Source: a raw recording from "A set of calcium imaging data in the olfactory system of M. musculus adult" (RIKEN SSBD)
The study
In vivo two-photon GCaMP imaging (Olympus FV1000) of the adult mouse olfactory system, from sensory neurons to mitral/tufted cells, comparing activity during nasal airflow and during odors.

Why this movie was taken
It is one of repeated trials at airflow rates 50, 100 and 300 (probably mL/min) in the same olfactory bulb field, posterior3; this is rate 50, trial 3. It was not selected for its content and may be uneventful. The signal is GCaMP (variant not recorded) in mitral/tufted cell dendrites in glomeruli. Both panels show the same 509 x 509 µm field, 1.99 µm per pixel. Left: fluorescence, fixed contrast, gamma 0.8, lightly smoothed. Right: dF/F against the mean of 0-9 s, 4 µm blur, detector offset not subtracted; black no change, red +30%, yellow +80%, white +150% or more, blue -25%, cyan -50%. 104 frames, 0.429 s apart, 3-frame running mean, 0.0-44.2 s of a 45 s recording. Airflow times are not recorded; an onset near 13 s is only inferred from sampled trials of the series, and the end is unknown. No motion or bleaching correction. Sniffs cannot be resolved; fast flicker or banding may be aliasing.

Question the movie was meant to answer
Does mitral/tufted dendrite fluorescence change during nasal airflow at rate 50, and if so when, where and in which direction?

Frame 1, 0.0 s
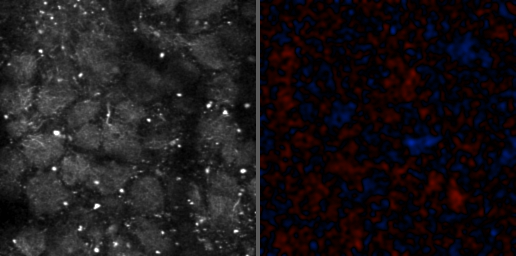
The apical dendrites of mitral and tufted cells carry the GCaMP here, and their tufts fill the glomeruli, which appear as hazy, closely packed rounded territories roughly 60-90 µm across. In the mouse, each glomerulus gathers axons from sensory neurons expressing one odorant receptor; these release glutamate onto the tufts, while periglomerular and short-axon cells shape the response, partly by inhibition. The unlabelled seams between tufts probably contain those interneurons' cell bodies, glia and vessels. A few fine bright processes are probably dendrite branches; the scattered bright puncta could be dendrites in cross-section or autofluorescent granules.

Airflow without added odor tests whether the nose's input alone moves this network. In other work, many olfactory sensory neurons respond to mechanical pressure as well as odorants, so flow could raise tuft calcium, while recruited inhibition could lower it.

At the start, well before the inferred onset, the tufts are near their resting calcium. Most of the field fluctuates weakly around baseline, but a few glomerulus-sized patches sit slightly below it and others slightly above. Such coherent patches suggest spontaneous or breathing-linked activity differing between glomeruli, although one frame cannot exclude small tissue movements or aliased sniff rhythm.

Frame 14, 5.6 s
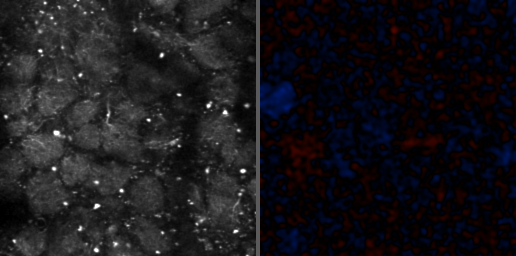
Before the inferred airflow onset, individual glomeruli are already rising and falling in calcium on their own schedules, by no more than about 15% and over a second or two. One central tuft goes from slightly below its average at 0.9 s to about 9% above it at 2.6 s, and the fine process at its margin changes with it more closely than with the other tufts it borders. That supports this process being an apical dendrite supplying that tuft. A glomerulus at the field's edge is raised at 3.4-3.9 s but low at 4.7-5.6 s, while its immediate neighbour is slightly raised at 4.7 s. The corner glomerulus swings most clearly, from about +9% at 3.0 s to -9% at 4.3 s, so it is spontaneously active.

Such sharp differences between neighbours make whole-field movement an unlikely explanation, though local shifts and aliased breathing remain possible. Probably, mitral and tufted cells sharing a glomerulus fire together; in other work, gap junctions and bursting external tufted cells synchronize them. The dips may be pauses in this activity rather than active inhibition. Any airflow response must exceed this ongoing fluctuation.

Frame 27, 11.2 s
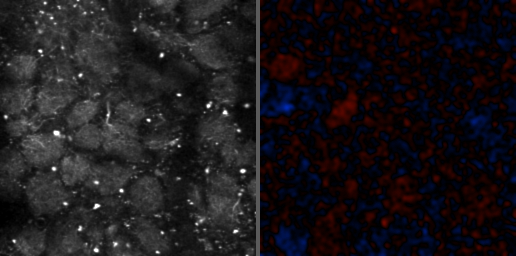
Several glomeruli now raise their calcium nearly together, a broader event than the isolated fluctuations before it, so their schedules are not entirely independent. After a quiet moment at 8.6 s, scattered tufts rise weakly at 9.4 s; by 10.3 s at least three separate glomeruli and a more diffuse central area are elevated, each by only about 10%. One of these tufts is back near baseline by 11.2 s, while two stay modestly raised. Because three frames are averaged, its true transient was probably shorter and larger.

The edge glomerulus, near baseline at 7.3-8.6 s, dips by a few percent at 9.0-9.9 s while its neighbours rise, as does another near the field's corner. This opposition argues against a whole-field focus change. Lateral inhibition through short-axon and periglomerular cells could produce it, but so could lost excitatory drive.

A deep breath or shared central input might recruit these tufts together. The rise precedes the inferred onset and mostly fades, so it is probably spontaneous, though the actual airflow time is unrecorded.

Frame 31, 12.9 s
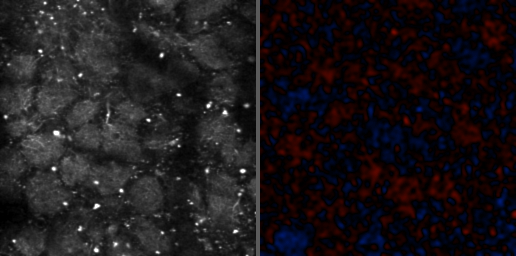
The shared rise ends without becoming a sustained response, and the glomeruli return to weak, separate fluctuations. By 11.6 s the two tufts still raised at 11.2 s have fallen close to baseline; the central one later recovers only faintly. This brevity fits a passing burst of mitral and tufted cell activity better than the start of steady drive from the nose.

The low states are small and intermittent. The edge glomerulus, briefly nearer baseline at 10.3-10.7 s, is only about 2-3% low here and nearly recovered by 12.9 s, with a similar weak dip in its neighbour. The corner glomerulus returns to baseline and dips again by about 6%, while a tuft beside the fine dendrite becomes weakly low from 12.0 s. Dips this small need no sustained inhibition: because the edge and corner glomeruli were active during the reference period, "low" may simply mean quiet.

Near the inferred onset, no tuft yet exceeds its earlier fluctuations, so an airflow response is not evident.

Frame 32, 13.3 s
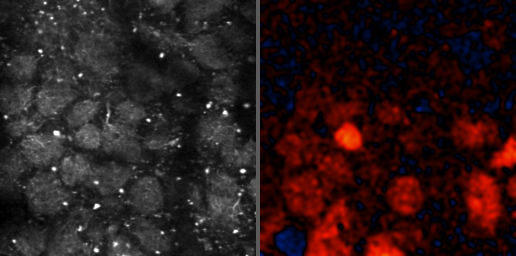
Many glomeruli now raise their calcium together, far more strongly than in the burst near 10 s, so a common excitatory input has probably arrived. Onset is abrupt: from near baseline at 12.9 s, one small central tuft passes +30%, as does one at the field's edge, while several others approach that level. Because three frames are averaged, the first true rise may be up to threefold larger. The timing matches the inferred airflow onset and fits flow-activated sensory neurons releasing glutamate onto mitral and tufted dendrites; in other work, airflow drives sensory axons in about half of glomeruli, with strength set by receptor type (PMC13116878). A deep breath could do the same, but repeat trials of this field begin to rise in the same scan, which makes a chance breath unlikely.

The small tuft brightens to a sharp border while adjoining tufts rise much less, pointing to glomerulus-specific drive rather than movement. The corner glomerulus stays low; since it was dipping beforehand, inhibition by the flow cannot be inferred from this frame. The quiet glomeruli in the upper third were probably scanned before the input arrived: the response grows steadily down the scan, in the repeats too.

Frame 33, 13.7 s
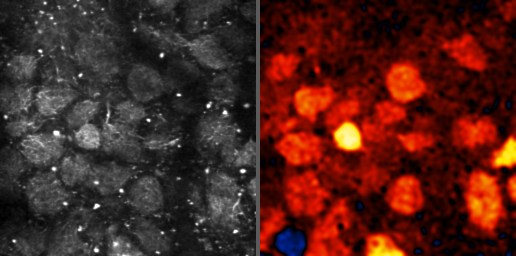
The shared excitation now reaches glomeruli across nearly the whole field, and its strength differs widely between them. Tufts in the upper third that were quiet at 13.3 s now reach roughly 25-40%, which supports the earlier suggestion that the scan passed them before the input arrived. The small central tuft is already near 115% and the edge tuft near 85%, while others directly beside the central one stay around 35% or below. This grading probably reflects differences in sensory input and local inhibition.

Frame averaging exaggerates the gradual build-up, because a sudden step would climb over three frames. Most lower glomeruli double, but the bottom one beside the corner gains only from about 20% to 26%, so its first burst may already be weakening.

The corner glomerulus moves the other way: it falls from about 6% to 10% below baseline, and more uniformly, while its neighbours rise. That makes active suppression, perhaps lateral inhibition, more plausible, although its dip began beforehand and it may simply lose excitatory drive.

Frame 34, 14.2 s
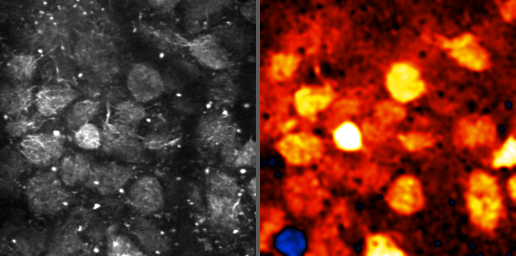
Excitation has reached nearly its full extent, and much of the remaining climb is the three-frame mean filling in. The central tuft passes +150%, the limit of the scale; allowing for the averaging, it was close to its full level about one frame after onset, so its input arrived almost as a step and is being held. The large round tuft above it roughly doubles to about 90%, and several other upper tufts climb to about 55-80%, as expected if the scan caught their onset one frame later.

Most lower glomeruli also gain, but the lower-left one slows near 30% and the bottom one flattens near 26%; with averaging allowed for, both bursts are already ending, as I suspected at 13.7 s. Such differences probably reflect how strongly each receptor type's axons are driven, with local inhibition setting the gain. In the upper-left tuft, an arc rises more than the rest, so its dendrites may not share input equally.

The weaker rise between glomeruli could be out-of-focus dendrites. The corner glomerulus deepens to about 15% below baseline as the others rise. In repeat trials it also falls only once the flow response starts, so this is probably suppression linked to the response, not the chance dip I considered earlier.

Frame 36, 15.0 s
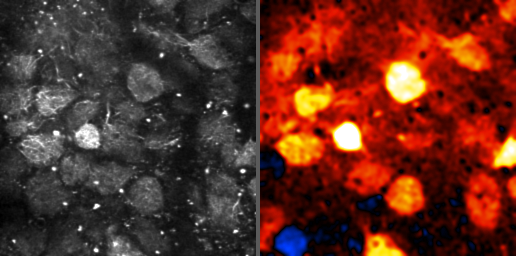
The shared excitation is now splitting into brief and sustained responses. The central tuft stays beyond +150%, and the large round tuft above it climbs from about 90% to 130%. The lower-left tuft, by contrast, drops from about 30% to 19% at 14.6 s and near 5% by 15.0 s, the bottom glomerulus falls to baseline, and the large tuft at lower right falls by half. The upper-right tuft with the fine processes still gains until 14.6 s, then declines. Allowing for the averaging, the briefest bursts lasted only about a second.

Because these diverge side by side, bleaching or a uniform focus shift is unlikely. Probably, strongly driven glomeruli keep receiving input, while sensory adaptation, presynaptic inhibition or lateral inhibition cuts others short.

The haze between lower glomeruli also fades, and patches at the left edge and beside the lower round tuft dip below baseline. The corner glomerulus falls further, to nearly 20% below. This fits spreading inhibition, though lost drive or local tissue movement could contribute.

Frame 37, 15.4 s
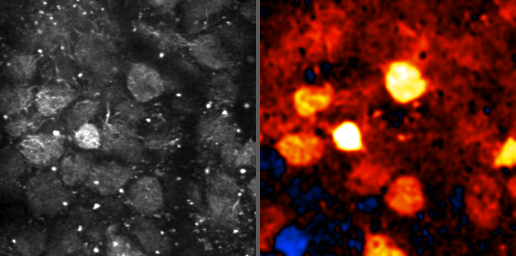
The weaker responses are ending while a few glomeruli keep high calcium, so activity is narrowing to the most strongly driven tufts. The upper-right tuft falls from roughly 50% to little above its surroundings in one frame. Because the three-frame mean would spread out such a fall, this probably marks a short, larger transient leaving the average, perhaps one burst of mitral and tufted cell firing. The faint tuft right of centre fades too.

The central tuft remains beyond +150%, but its raw fluorescence, highest at 14.6 s, is already slipping; the large round tuft stays above 100% after only a slight loss. The left, edge and lower tufts decline moderately, so the whole sustained group is weakening, probably through sensory adaptation or growing inhibition.

The lower-left tuft now has patches below baseline, as does tissue just beneath the large round tuft. Feedback or lateral inhibition, or a pause after firing, could explain this undershoot, but these weak, patchy dips are near the noise. The corner glomerulus stays about 20% low.

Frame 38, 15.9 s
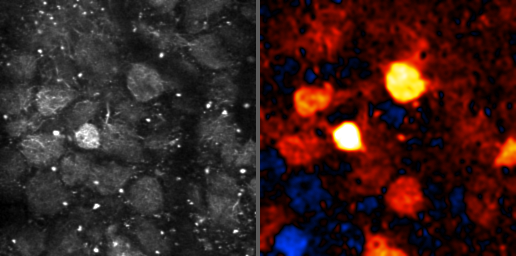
Excitation keeps withdrawing at different rates, leaving the central tuft and the large round tuft above it as the main active glomeruli. The tuft just left of the central one loses more than half its response, to around 23%, and the tuft above that falls from about 60% to 45%. The large round tuft loses less, to roughly 100%. Indicator decay alone should not give neighbours such different rates, so the large tuft probably still receives input while the others lose theirs through adaptation or inhibition. The central tuft stays beyond the scale, but its raw fluorescence continues the slow decline it began after 14.6 s.

The lower-left tuft is now low across most of its area, so its dip no longer looks like the noise I suspected at 15.4 s. The patch beneath the large round tuft has also spread and joined up, and weak dips appear at upper left. Such local undershoots after excitation favour delayed inhibition or a pause in firing, although quieting below an active reference period would look similar.

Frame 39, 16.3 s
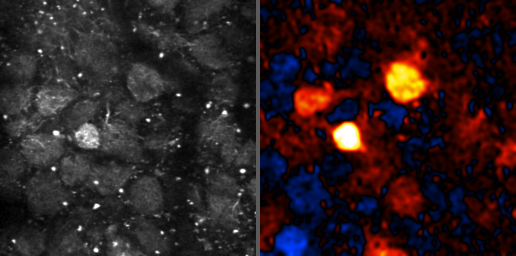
Excitation keeps draining away while more glomeruli fall below their resting average, so the network is shifting from shared drive towards a few active tufts among quiet ones. The central tuft's slow decline now shows on the scale, with its lower margin under +150%; in raw fluorescence it has lost over a quarter of its peak response. The large round tuft drops from about 100% to 80%. The edge tuft loses about two thirds of its response, and the tuft left of the central one falls from about 23% to below 10%. Adaptation of weaker inputs or growing inhibition could explain this unequal decay.

The dim glomerulus directly above the central tuft now dips as a unit, matching its anatomical outline, and the one just below it begins to follow. Their closeness to the strongest responder suggests lateral inhibition through periglomerular or short-axon cells. But dips also appear far away, at upper left and along the right side, so a broader pause in firing, or delayed blood-volume change absorbing light, may contribute.

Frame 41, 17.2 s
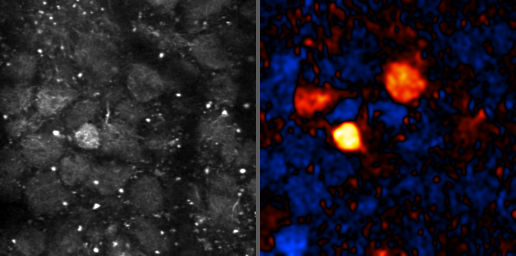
The shared excitation has nearly ended, leaving three clearly active glomeruli in a network that is mostly slightly below its resting level. The central tuft has dropped within the scale, to roughly 120%, and the large round tuft falls from about 80% to 45-50%. It loses a nearly constant quarter per frame, so its input has probably stopped holding it up and calcium is draining away. The upper-left tuft stays near 30%, which suggests continued drive there. The lower round tuft and the one at the right edge lose nearly all their remaining response by 16.7 s.

Weak dips of about 5-13% now join across the left, lower and right parts of the field, including the haze between glomeruli. This weakens my 16.3 s emphasis on inhibition from nearby strong responders. A broad pause in firing, bulb-wide inhibition or a delayed blood-volume increase fits better; a small focus shift could add to it, though not explain the tufts' unequal decay. The corner glomerulus barely changes: it fell with the first excitation, about three seconds earlier, so its low state is largely separate from this new dip.

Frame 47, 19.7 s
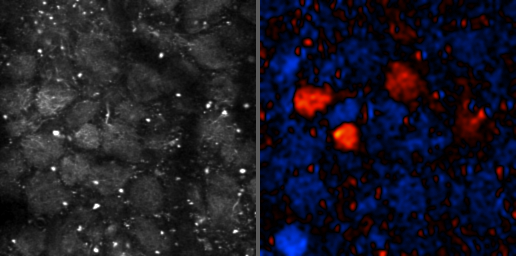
The few glomeruli still active now follow separate courses, so their drive is ending at different times. The central tuft slips from about 120% to 100% at 18.0 s, then falls faster, to about 36% by 19.3 s, and levels near 35%. Simple indicator decay would slow rather than speed up, so firing was probably holding its calcium up until input weakened or inhibition grew. The large round tuft fades more smoothly, to about 15-20%.

The upper-left tuft, in contrast, keeps about 30% and becomes slightly more uniform, now nearly matching the central one. It probably has slower-adapting or continuing input; bleaching cannot explain such differences. A tuft toward the right edge fades, then returns weakly by 19.3 s, no more than its spontaneous fluctuations.

The broad dip persists without clearly deepening, near 10% in many tufts and more in some than others. This duration makes a brief post-firing pause less likely, leaving reduced ongoing activity, lasting inhibition or blood volume, with some bleaching possible.

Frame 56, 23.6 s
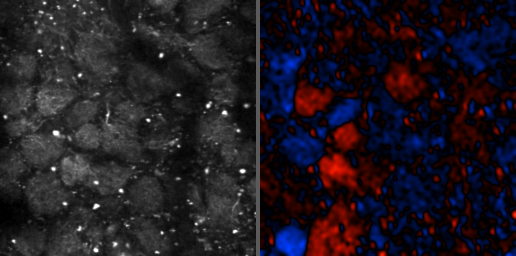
Activity is passing from the glomeruli first driven to a different set. The central tuft holds near 35-40% until 21.0 s, then drops to about 11% by 22.3 s, a second plateau-and-fall that suggests firing was sustained until its input weakened. The upper-left tuft fades more gradually to about 15%.

Meanwhile, a bottom glomerulus beside the corner one begins rising around 21.5 s, and the tuft just below the central one follows by 22.3 s, reaching about 25-30% at 23.6 s. This climb outlasts the three-frame averaging, so recruitment is probably gradual: delayed input or release from inhibition. A chance spontaneous rise is unlikely, because in repeat trials the same tuft begins climbing at 22-23.6 s. Because the bottom glomerulus starts before the central tuft's main fall, release from that tuft alone is unlikely.

The lower-left tuft recovers to baseline, arguing against bleaching as the main cause of its dip. The glomerulus above the central tuft stays low despite that tuft's decline, weakening the case for inhibition driven by it. The corner glomerulus remains about 20% low.

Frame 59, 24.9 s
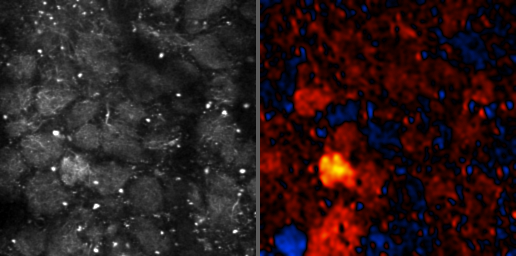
The tuft just below the central one now turns its gradual rise into a strong response of its own, about 11 s after the inferred airflow onset. It climbs from about 28% to 43% by 24.0 s, 60% at 24.5 s, then to around 70%. It far exceeds the pre-flow fluctuations and recurs at this time in repeat trials. In one repeat at a faster flow, sustained excitation of the central tuft collapses from about 23.6 s, so the flow probably stops near then and this may be an OFF response; other work finds such responses in bulb interneurons around glomeruli (PMC3578271). Regenerative firing, with external tufted cells recruiting mitral cells, could add the steep climb.

At the same time the broad dip lifts. The glomerulus left of the central tuft returns to baseline between 24.5 and 24.9 s, the one above it partly recovers, and much of the field turns slightly positive. Weakening inhibition or falling blood volume would fit; the slight sideways drift does not reverse, and bleaching would not recover. But the strong tuft rose first, so any release probably amplified rather than started its response. The central and large round tufts stay near 10-15%. The corner glomerulus, still about 15% low, has begun to recover from its 20% plateau, so it shares in this lifting.

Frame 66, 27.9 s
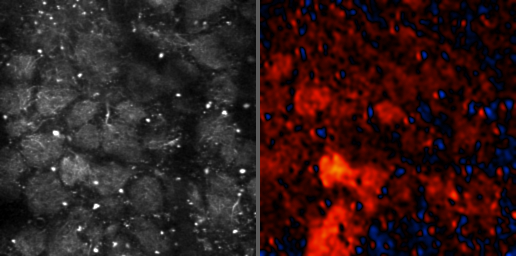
The late wave of activity now spreads over more glomeruli while its strongest member weakens. The tuft just below the central one peaks near 80% at 25.3 s, falls to about 50-55% by 26.6 s, then settles near 50%. That early drop and slower tail suggest firing slackened without stopping, through adaptation or inhibition. Its right-hand neighbour reaches about 20-25%, the bottom glomerulus grows to about 30%, and the tuft to the right of the fine dendrite climbs from near baseline to about 20%. The central tuft, first to respond strongly, returns to baseline.

The corner glomerulus, low since the first excitation began, continues the recovery it began near 24 s and is at baseline by 27.9 s. It does so while the adjoining bottom glomerulus strengthens, which argues against inhibition from that neighbour. Its recovery alongside the last of the dip around the central tuft suggests a common cause: a shared loss of inhibition or returning excitatory drive. If the airflow has recently ended, as repeat trials suggest, both would follow from its removal.

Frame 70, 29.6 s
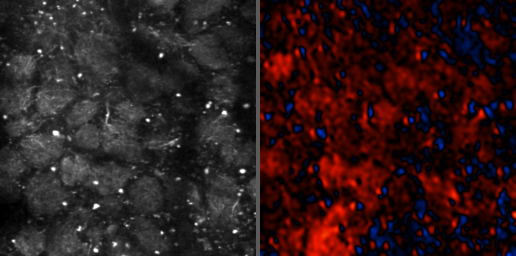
The late wave is now waning, but its glomeruli lose activity at different times, so they probably keep separate sources of drive. The tuft just below the central one falls steadily from about 50% to near 20%, so the level I described at 27.9 s was only a pause in its decline. Its right-hand neighbour holds until 28.8 s before weakening. The upper-left tuft drops sooner, by about a third between 27.9 and 28.8 s, whereas the bottom glomerulus keeps roughly 25%. A second upper-left tuft, nearer the field's edge and low during the broad dip, instead rises to about 25% by 29.2 s. Adaptation or feedback inhibition could end each burst at its own time.

The corner glomerulus turns positive, to about 13%, as the bottom one begins to fade, a continued recovery that favours restored excitation or released inhibition. Near the upper-right edge, part of a tuft dips slightly and the dip enlarges through 29.6 s. That could be local quieting, but paired gains and losses flanking the fine dendrite show slight tissue displacement, about 1.5 µm by now, which could contribute.

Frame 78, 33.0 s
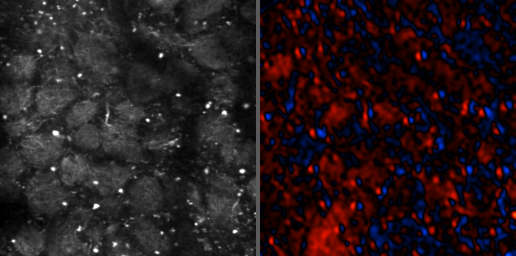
The late wave gives way to small, separately timed bursts, so the network is probably returning to the weakly coordinated activity seen before the inferred onset. The tuft just below the central one fades further, to about 10%, and its right-hand neighbour drops after 31.8 s. The bottom glomerulus declines to about 17%, so it still appears to have its own drive. The second upper-left tuft, nearer the edge, briefly reaches about 28% near 31.3 s, then halves by 32.6 s, while the tuft that held the long plateau after the first response falls to about 5%: these two neighbours are not driven together.

The tuft to the right of the fine dendrite brightens to about 15% at 30.9-31.3 s, whereas the one to its left stays near baseline, then rises to nearly 10% by 32.6 s. Each changes across its own territory, so slight displacement cannot easily explain this alternation; separate inputs or mutual inhibition could.

The corner glomerulus strengthens to about 20% near 30 s, then falls to about 5% by 33.0 s, so its positive phase was a transient, not lasting excitation. The tuft left of the central one dips weakly from 30.0 s onward, probably local quieting or inhibition.

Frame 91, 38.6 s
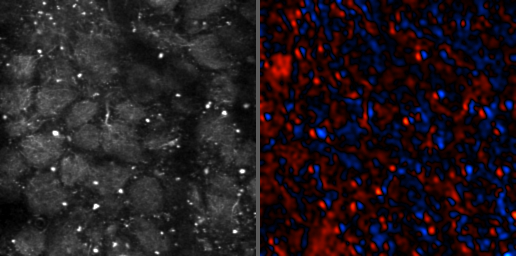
The network now produces one more weak, staggered burst and then quiets, much like the brief event near 10 s, so this is probably spontaneous or breath-linked activity rather than a new airflow response. The tuft left of the central one switches from slightly low at 33.0 s to about 12% above baseline at 33.9 s, before other left-side tufts and the right-hand neighbour of the late responder brighten to about 11-20% at 34.7-35.2 s. It is low again by 36.0-36.9 s, then weakly positive. Its earlier dip was therefore part of a reversible fluctuation, not lasting suppression.

The tufts flanking the fine dendrite stay raised together at about 10% to 34.8 s and fade by 36.9 s, which weakens the mutual inhibition I suggested at 33.0 s. The bottom glomerulus loses its late activity gradually, to about 11%. The upper-left tuft that held the long plateau is back at baseline by 36.0 s, while the second one, nearer the edge, keeps 15-20%, suggesting its own continuing drive. Weak dips spread elsewhere after the burst; reduced firing or inhibition is likely, though slight tissue displacement or bleaching could contribute.

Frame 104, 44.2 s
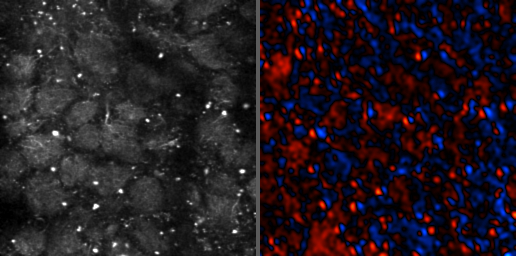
The network ends the recording in small, separately timed bursts, with no new shared response. The tuft left of the fine dendrite rises by about 6% at 39.5 s, is near baseline at 40.3 s, and reaches about 9% at 43.3 s before fading. Its right-hand partner rises with it at 39.5 s but only after it at 44.2 s, so their coupling is loose, probably reflecting separate input with occasional shared drive. The tuft left of the central one dips at 40.3-41.2 s and recovers by 42.5 s, another reversible fluctuation. The corner glomerulus rises briefly to about 15% at 39.0-39.9 s.

The bottom glomerulus and the upper-left tuft nearer the edge stay about 10-20% raised, so the bottom one levels off rather than continuing the decline I described at 38.6 s. Ongoing drive or slow focus drift could explain this; the tissue has also slid about 2 µm sideways by now.

Overall, calcium rose near 13 s across many glomeruli while one was suppressed, then a broad weak dip and a later, local wave followed. Repeat trials of this field show the same sequence at nearly the same times, which ties it to the airflow far better than this trial alone could.

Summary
Each glomerulus gathers axons from sensory neurons sharing one receptor; these excite mitral and tufted dendrites, while periglomerular and short-axon cells can restrain them. From 0 to 12.9 s, glomeruli showed weak, mostly separate calcium fluctuations within about 15%, with one brief shared rise near 10 s. At 13.3-14.2 s, calcium rose abruptly across most of the field, by about 30% in some tufts and beyond 150% in the central one, while the corner glomerulus fell to about 20% below baseline. The briefest bursts ended within a second or so and most weaker responses by about 16 s. The central and large round tufts stayed active longer; the central one weakened from about 15 s and fell unevenly until about 22 s. From about 16 s, many other glomeruli dipped by about 5-13%, probably through reduced firing or inhibition, although blood volume could contribute. A local late wave began near 21.5 s and peaked near 80% around 25.3 s in the tuft below the central one, as the dip lifted and the corner glomerulus recovered. By 33 s the network had largely returned to small, staggered fluctuations, which lasted until 44.2 s.

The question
Yes, very probably. Mitral and tufted dendrite calcium changes mainly upward, abruptly at 13.3-14.2 s, in glomeruli across most of the field but with very unequal strength (13.7 s). A few tufts sustain it, one is suppressed from the start (14.2 s), others dip later (16.3 s), and one local group rises late (24.9 s). Unequal, glomerulus-shaped changes make movement or bleaching unlikely causes, and the tissue drifted only about 2 µm. Five other trials of this field (two more at rate 50, two at 100, one at 300) begin in the same scan and repeat the main pattern, so a chance breath or spontaneous burst cannot explain it. At 300, excitation of the central tuft lasts until about 23.5 s, then collapses, which suggests flow from about 13 s to about 23 s and places the late wave near its end. The airflow times remain unrecorded, no flow-free control was seen, and valve or odor cues are not excluded. The unsubtracted offset makes percentages approximate, and probably too small.

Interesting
1. The tuft below the central one joined the first response only briefly, at about 30%, yet peaked more strongly about 12 s later. The late peak recurs in all six trials, close to the probable end of flow, so an OFF response or release from inhibition is likely; OFF responses are known in bulb interneurons around glomeruli (PMC3578271). However, at rate 50 its rise starts slightly before 23.5 s. Varying airflow duration would show whether it follows onset or offset, and imaging sensory axons would test for late input.

2. The corner glomerulus fell as the others rose, stayed about 20% low for some ten seconds, and recovered from about 24 s to 28 s. The same fall and recovery appear in all six trials, so suppression linked to the flow is well supported; whether it is lateral inhibition or lost sensory drive is not. Local GABA receptor block and imaging of its sensory axons could separate these.

3. The central tuft fell in plateaus (drops near 19 s and 21-22 s), while the large round tuft declined smoothly. Repeat trials also decline unevenly but with differently timed steps, so the steps may be chance bursts of firing on a waning input. At 300 this tuft barely weakened until about 23 s, as if stronger flow sustained its drive. Only one such trial was seen; more trials, with breathing recorded and sensory axons imaged, would test it.

